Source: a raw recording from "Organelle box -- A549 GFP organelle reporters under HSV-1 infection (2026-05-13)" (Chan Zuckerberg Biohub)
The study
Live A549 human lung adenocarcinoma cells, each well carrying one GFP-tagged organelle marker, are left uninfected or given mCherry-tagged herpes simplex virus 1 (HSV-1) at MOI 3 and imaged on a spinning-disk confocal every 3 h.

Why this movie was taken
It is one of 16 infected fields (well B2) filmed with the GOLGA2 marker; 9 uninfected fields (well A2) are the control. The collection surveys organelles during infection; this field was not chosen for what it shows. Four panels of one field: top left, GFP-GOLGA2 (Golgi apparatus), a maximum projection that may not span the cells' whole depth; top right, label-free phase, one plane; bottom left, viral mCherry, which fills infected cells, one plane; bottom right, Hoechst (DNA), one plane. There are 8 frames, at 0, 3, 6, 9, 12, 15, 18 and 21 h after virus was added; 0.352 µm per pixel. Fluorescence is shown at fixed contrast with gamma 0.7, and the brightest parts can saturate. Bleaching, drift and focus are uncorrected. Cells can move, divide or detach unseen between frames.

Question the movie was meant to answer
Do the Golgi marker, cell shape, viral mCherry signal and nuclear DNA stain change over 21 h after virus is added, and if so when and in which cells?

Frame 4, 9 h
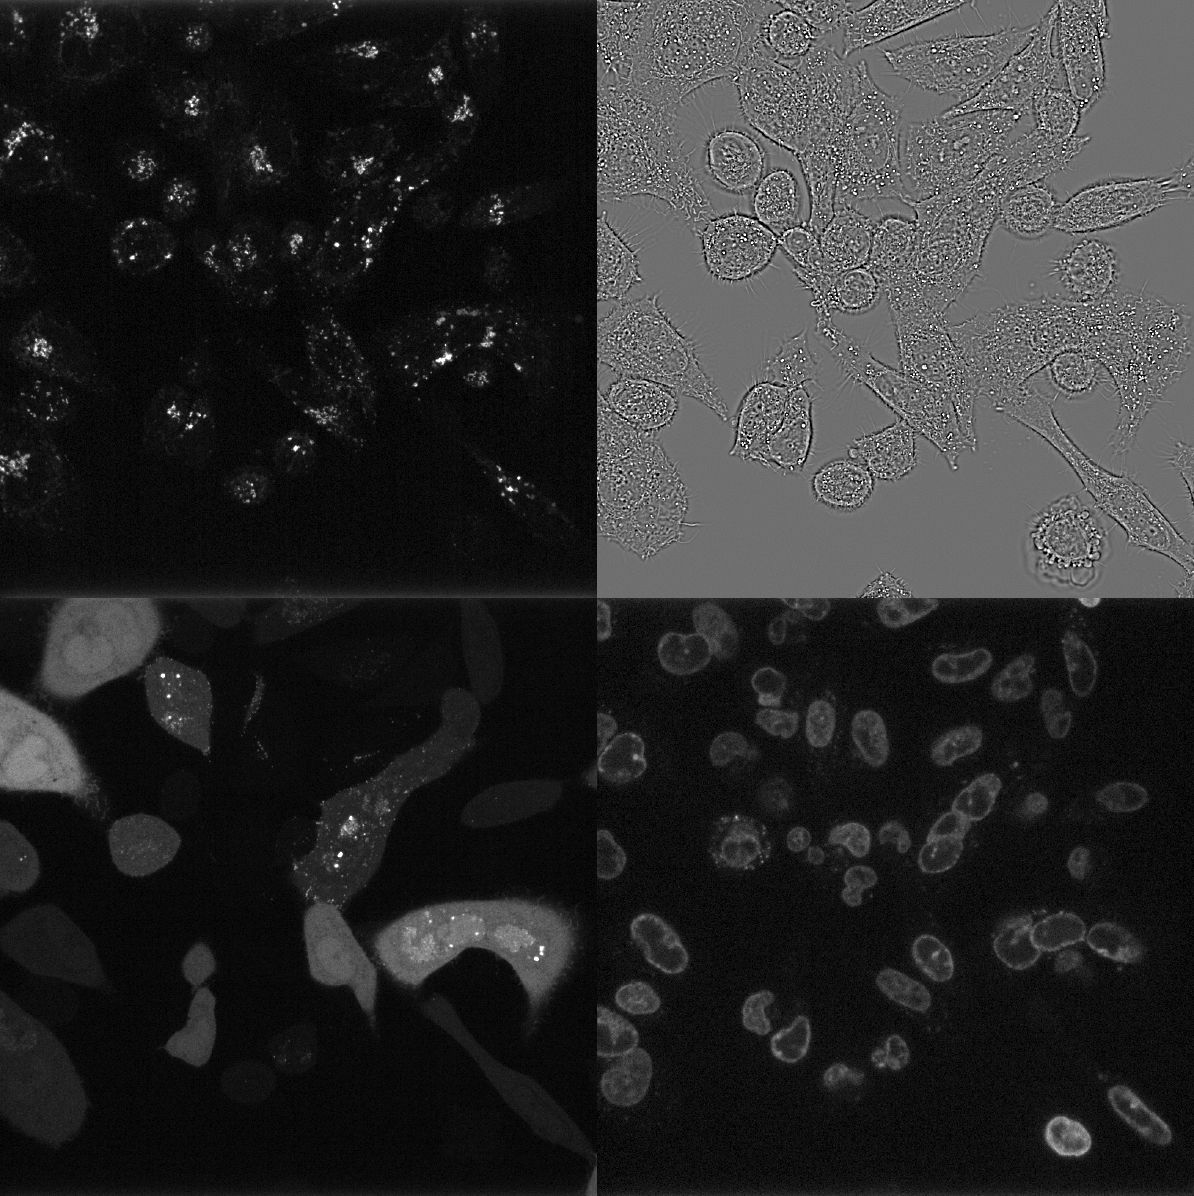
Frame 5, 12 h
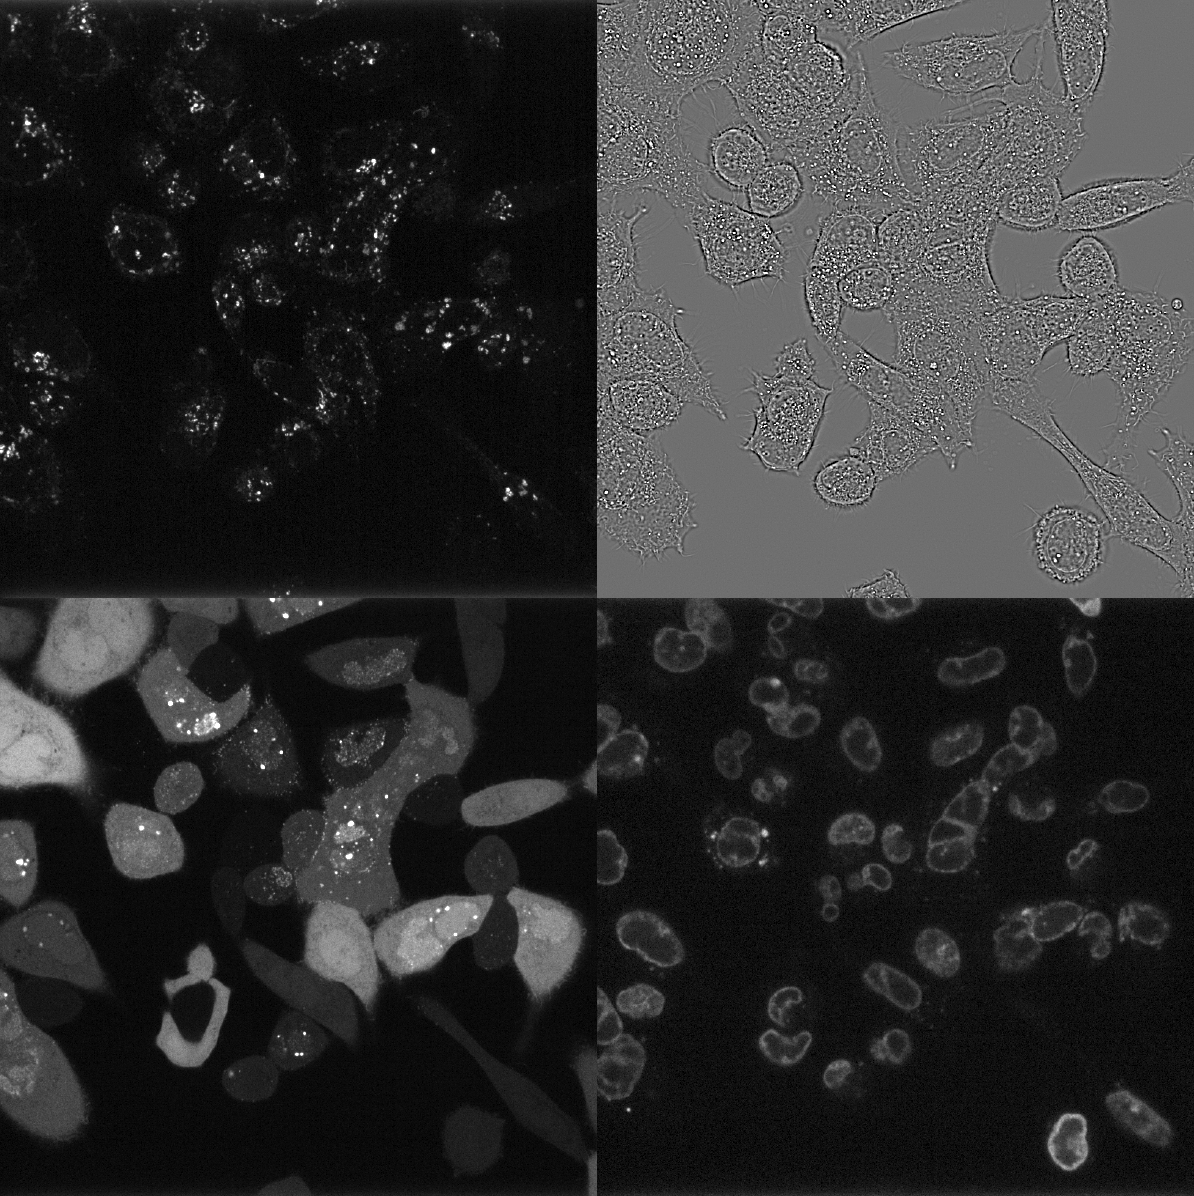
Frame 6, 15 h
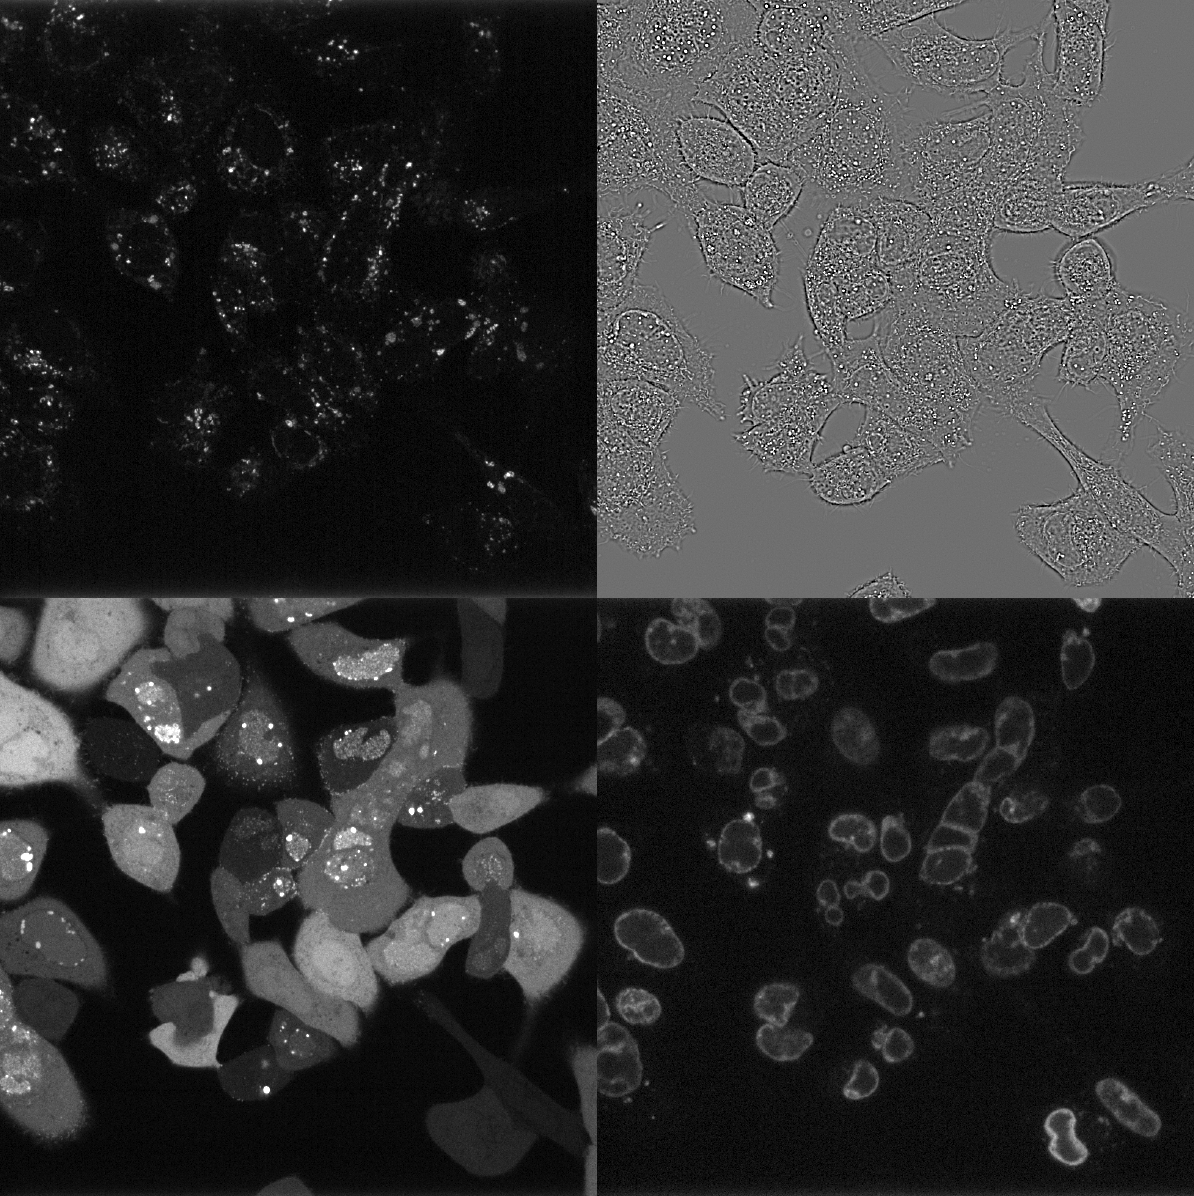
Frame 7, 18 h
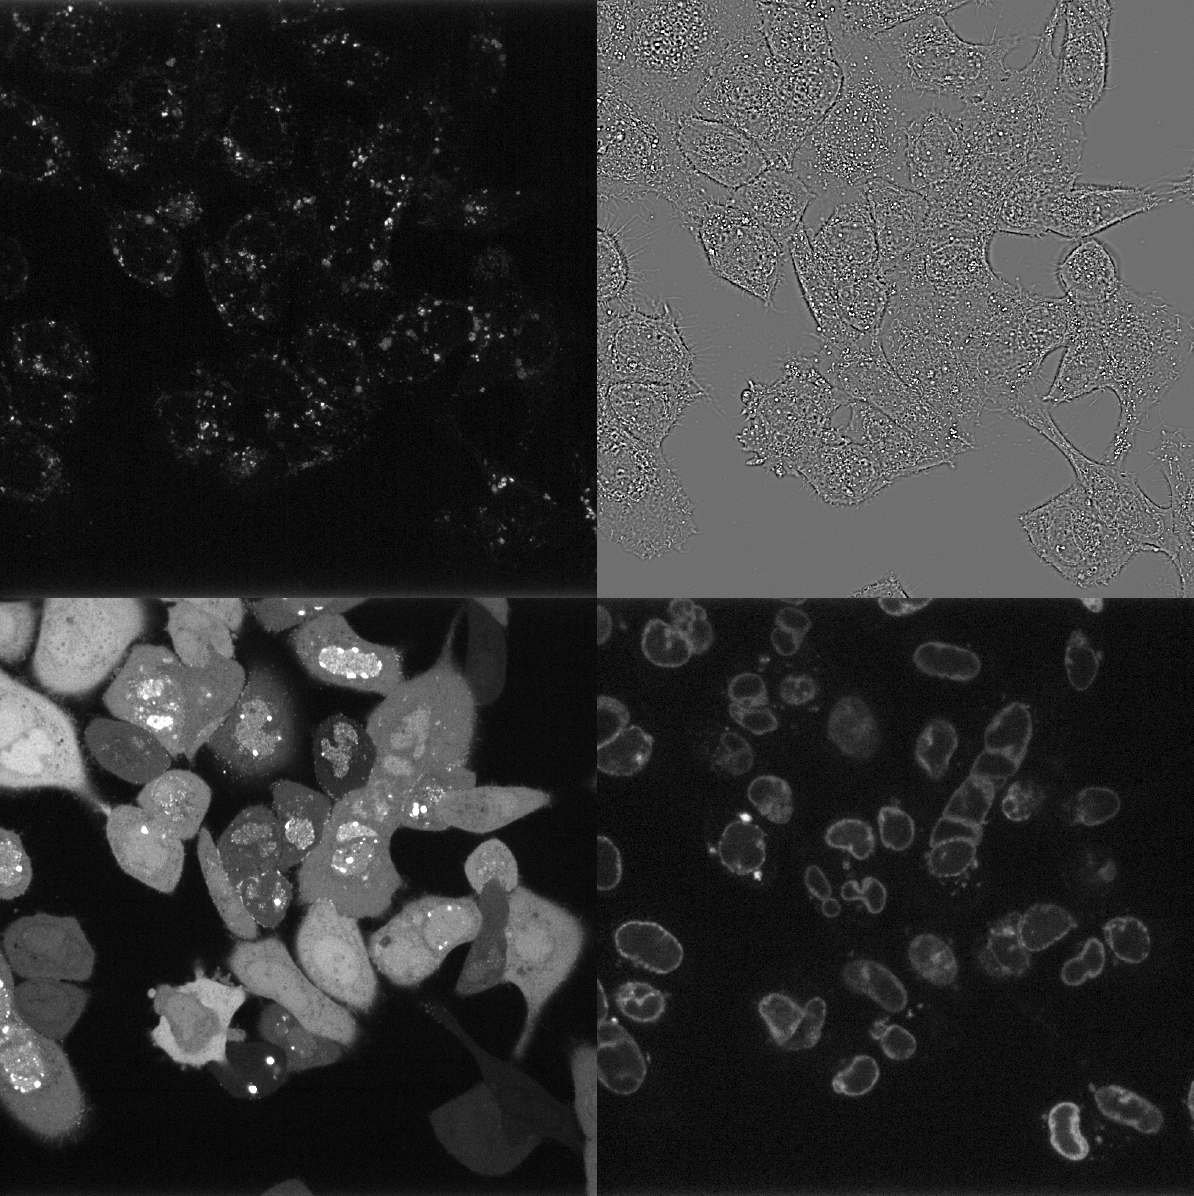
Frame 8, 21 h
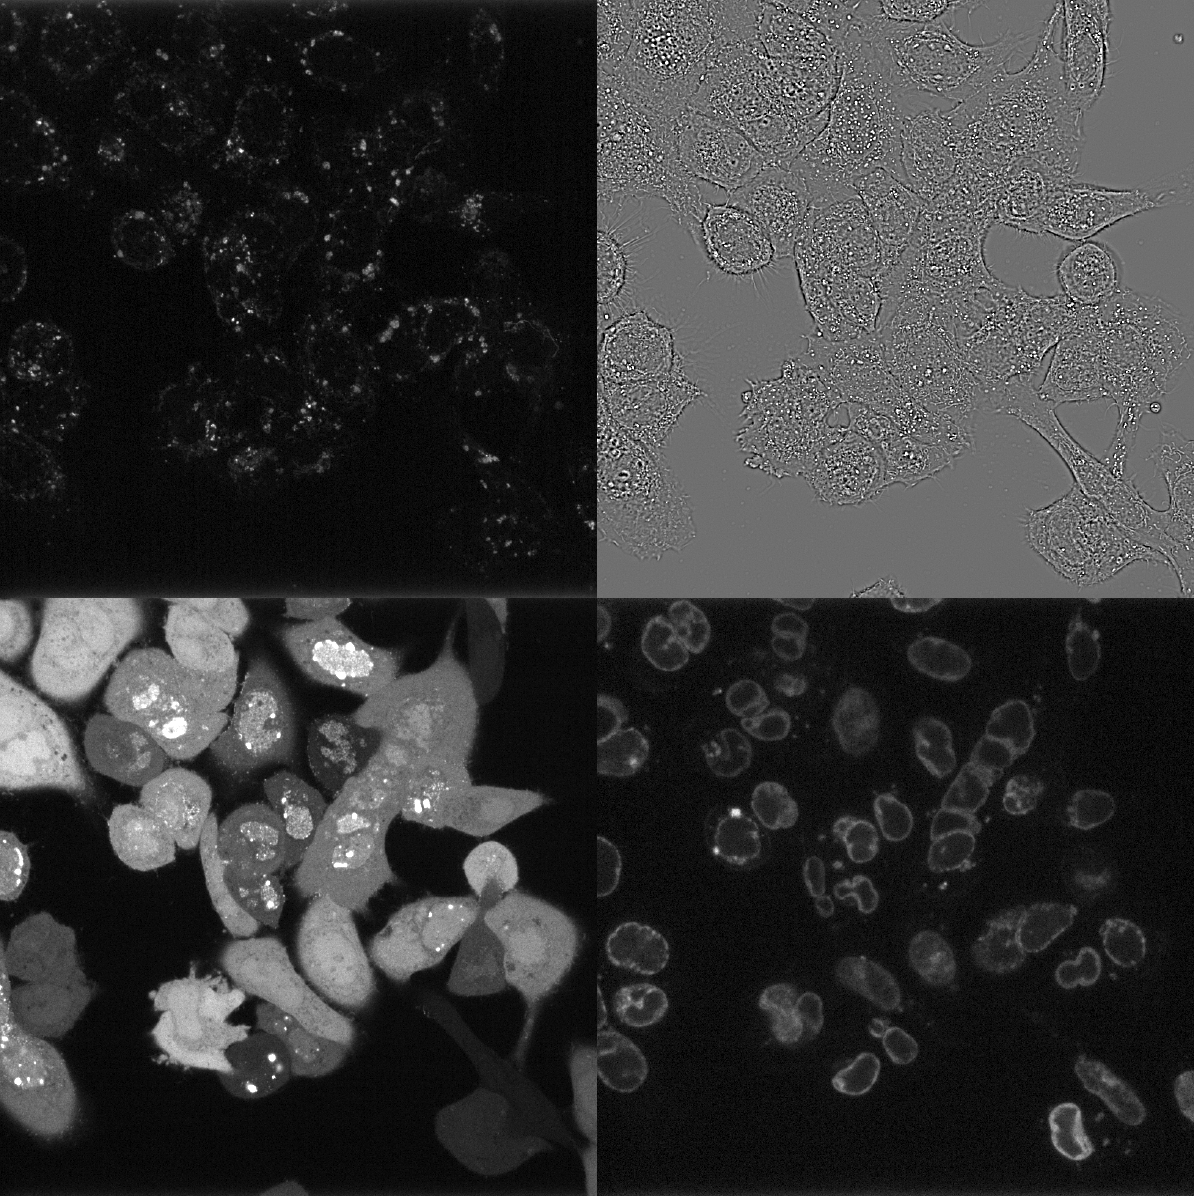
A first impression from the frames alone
One infected cell encloses a living neighbour (cell-in-cell-like), and the enclosed cell then expresses virus without mixing. Seen: at 9 h the future outer cell is a small, dim, pear-shaped body with no hollow. By 12 h it is one of the brightest cells and forms a closed mCherry ring around a dark interior. At 15 h the ring is partly open around a moderately positive inner cell. At 18-21 h the inner cell is again nearly surrounded, brightens, and keeps a sharp border, while the outer cell carries spiky protrusions. Both nuclei are indented. Inference: this resembles entosis or incomplete engulfment, perhaps favoured because cells had just rounded and lost their hold on the substrate. It differs from the syncytium because two membranes seem to persist for about 9 h. Close wrapping could also deliver virus directly to the inner cell. Overlap in one optical plane could imitate enclosure.

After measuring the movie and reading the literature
Infected cell partly wraps its neighbour, then reopens
In one pair of cells in a herpes-infected culture, a brightly infected cell curled almost all the way round its living neighbour at one time point (12 h), but the wrap had a gap and had opened by 15 h, so the single-plane images show close wrapping, not one cell truly inside another.

What cannot be shown comes first. One optical plane without a membrane marker cannot prove enclosure, and uninfected cells carry no cytoplasmic label, so the control frequency that the first reader asked for cannot be measured here. The boldest claim left is one pair at one time point.

In that pair an early-infected cell does something striking. At 9 h it lies beside a dark neighbour; phase shows two cells and Hoechst two nuclei. By 12 h its mCherry-filled cytoplasm runs round most of the neighbour's outline: 85-89% at my first thresholds, 86% by rays from the nucleus, and a median of 84% (range 44-88%) across settings. The dark centre is a cell, because it holds a nucleus.

The enclosure reading needs narrowing. The ring has a gap at 12 h. At 15 h only about 54% of the inner cell's edge is covered and it reaches the free border; at 18 h about 63% is covered. The border is sharp at 18 h, but at 21 h the sampled regions are equally bright (0.599 and 0.601) and only a faint band separates them.

I read this as incomplete, reversible wrapping in the imaged plane; simple stacking remains possible. Near-closed wrapping occurred in 1 of 560 nucleus-frames in four infected fields, all from one well, and in none of the three other fields; 3 of 560 reached 75%, one of them probably crowding. Lesser wraps appear in B_2_0, B_2_9 and elsewhere in this field, whereas B_2_15 had none at 40% or more. The two uninfected fields showed no obvious cell-in-cell figure, which is weak evidence.

The nearest opened work, entosis in adherent cells (PMC5624876), shares the encircling protrusion and crescent nucleus but shows complete coverage and a compact inner cell, without virus. Late HSV-1 infection is itself known to cause rounding, blebs, fine protrusions and indented nuclei (PMC7948757). What remains new is a single incomplete example in an infected culture.

'Without mixing' is not established. The wrapped cell ended brighter than all 14 tracked peers from similar starting levels (0.60 against 0.11-0.50), and the only other similar jump was in a touching pair whose border faded. Against leakage, the outer cell kept gaining signal. Fast ordinary infection, slow leakage, thickening or a focus shift would look alike. Delivery of virus by the wrap, and any causal role of infection, are untested.

mCherry and Hoechst are single planes, so projection did not make the ring, but one plane could exaggerate it. The archive's phase z-stacks are the cheapest next test.

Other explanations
(a) True cell-in-cell or entosis with escape, about 12%. FOR: median 84% wrap, crescent outer nucleus, published escape of internalised cells (PMC10907354). AGAINST: gap at 12 h, no vacuole or compact inner cell, re-exposure by 15 h, no killing seen by 21 h. Needs z-stacks with a membrane dye; cannot be run here.
(b) Stacking or chance overlap in z without active wrapping, about 15%. FOR: a single plane; nuclei overlap at 18-21 h; 1 of 560 is compatible with crowding. AGAINST: at 12 h the hole is near background, the nuclei do not overlap, and phase outlines agree with the mCherry border.
(c) Partial fusion or leakage, as an added process, about 10-15% (not exclusive). FOR: the inner rise (0.127, 0.379, 0.599) exceeds 14 tracked nuclei of similar 15 h brightness (21 h: 0.11-0.50); the one other tracked nucleus of 101 jumping by more than 0.2 from below 0.2 (B_2_15, 0.09 to 0.34) touches a bright neighbour and their border fades. AGAINST: the outer cell gains rather than loses (0.336, 0.403, 0.488, 0.611) and a faint border remains. Thickening or a focus shift could brighten both.
(d) Vacuole: excluded by the nucleus inside. (e) Saturation: excluded.

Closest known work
Nearest: PMC5624876 (opened, passages): entosis in adherent A431 and MCF7, 1.5-2% of cells. Same: crescent outer nucleus, flattened protrusion encircling the other cell, release in some cases. Differs: full coverage shown by scanning EM, rounded compact inner cell in a vacuole, no virus. Left as new: only that one HSV-1-infected A549 cell made a similar, incomplete and transient in-plane wrap.
PMC10907354 (opened, passages): entosis review; crescent nucleus, escape of 12-18% of inner cells.
PMC7948757 (opened, passages): HSV-1 reporter; late cells round up, bleb, form thin protrusions and have indented nuclei, with strong cell-to-cell variation. No wrapping in the passages returned.
PMC9102690 (opened): entosis review; no match for virus, viral or A549.
PMC5505699 (not opened; abstract): mitotic entosis in adherent cells.
Lead from memory, not found in the searches: Epstein-Barr 'in-cell infection' of epithelial cells.

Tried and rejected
Vacuole: rejected (nucleus inside). Saturation: rejected. Full closure at 12 h: rejected by raw values; 3 of 30 threshold settings leaked through the gap. Threshold dependence: the 12 h figure spans 44-88%, so '85-89%' is near the top of the range. Donor loss: not seen; the outer cell's 18-21 h gain (0.12) exceeds the 90th percentile of 29 peers (0.062). Nuclear indentation as a sign of engulfment: rejected; nuclear objects with solidity below 0.9 rise from 3% to 36% in the main movie, but one control also reaches 36% at 21 h, and touching nuclei contaminate the measure. Ray-test limits: it counts crowding by several cells and bright nuclei as wrap, and a nucleus counts once per frame, so 560 is not independent cells. Automatic tracks (101, some duplicates) may swap cells over 3 h and give only a rough peer range. Projection: mCherry and Hoechst are single planes, not projections; only GFP is projected, so Golgi spots cannot be assigned to a depth. Ten searches found no HSV-1 cell-in-cell report; they cover titles and abstracts only.

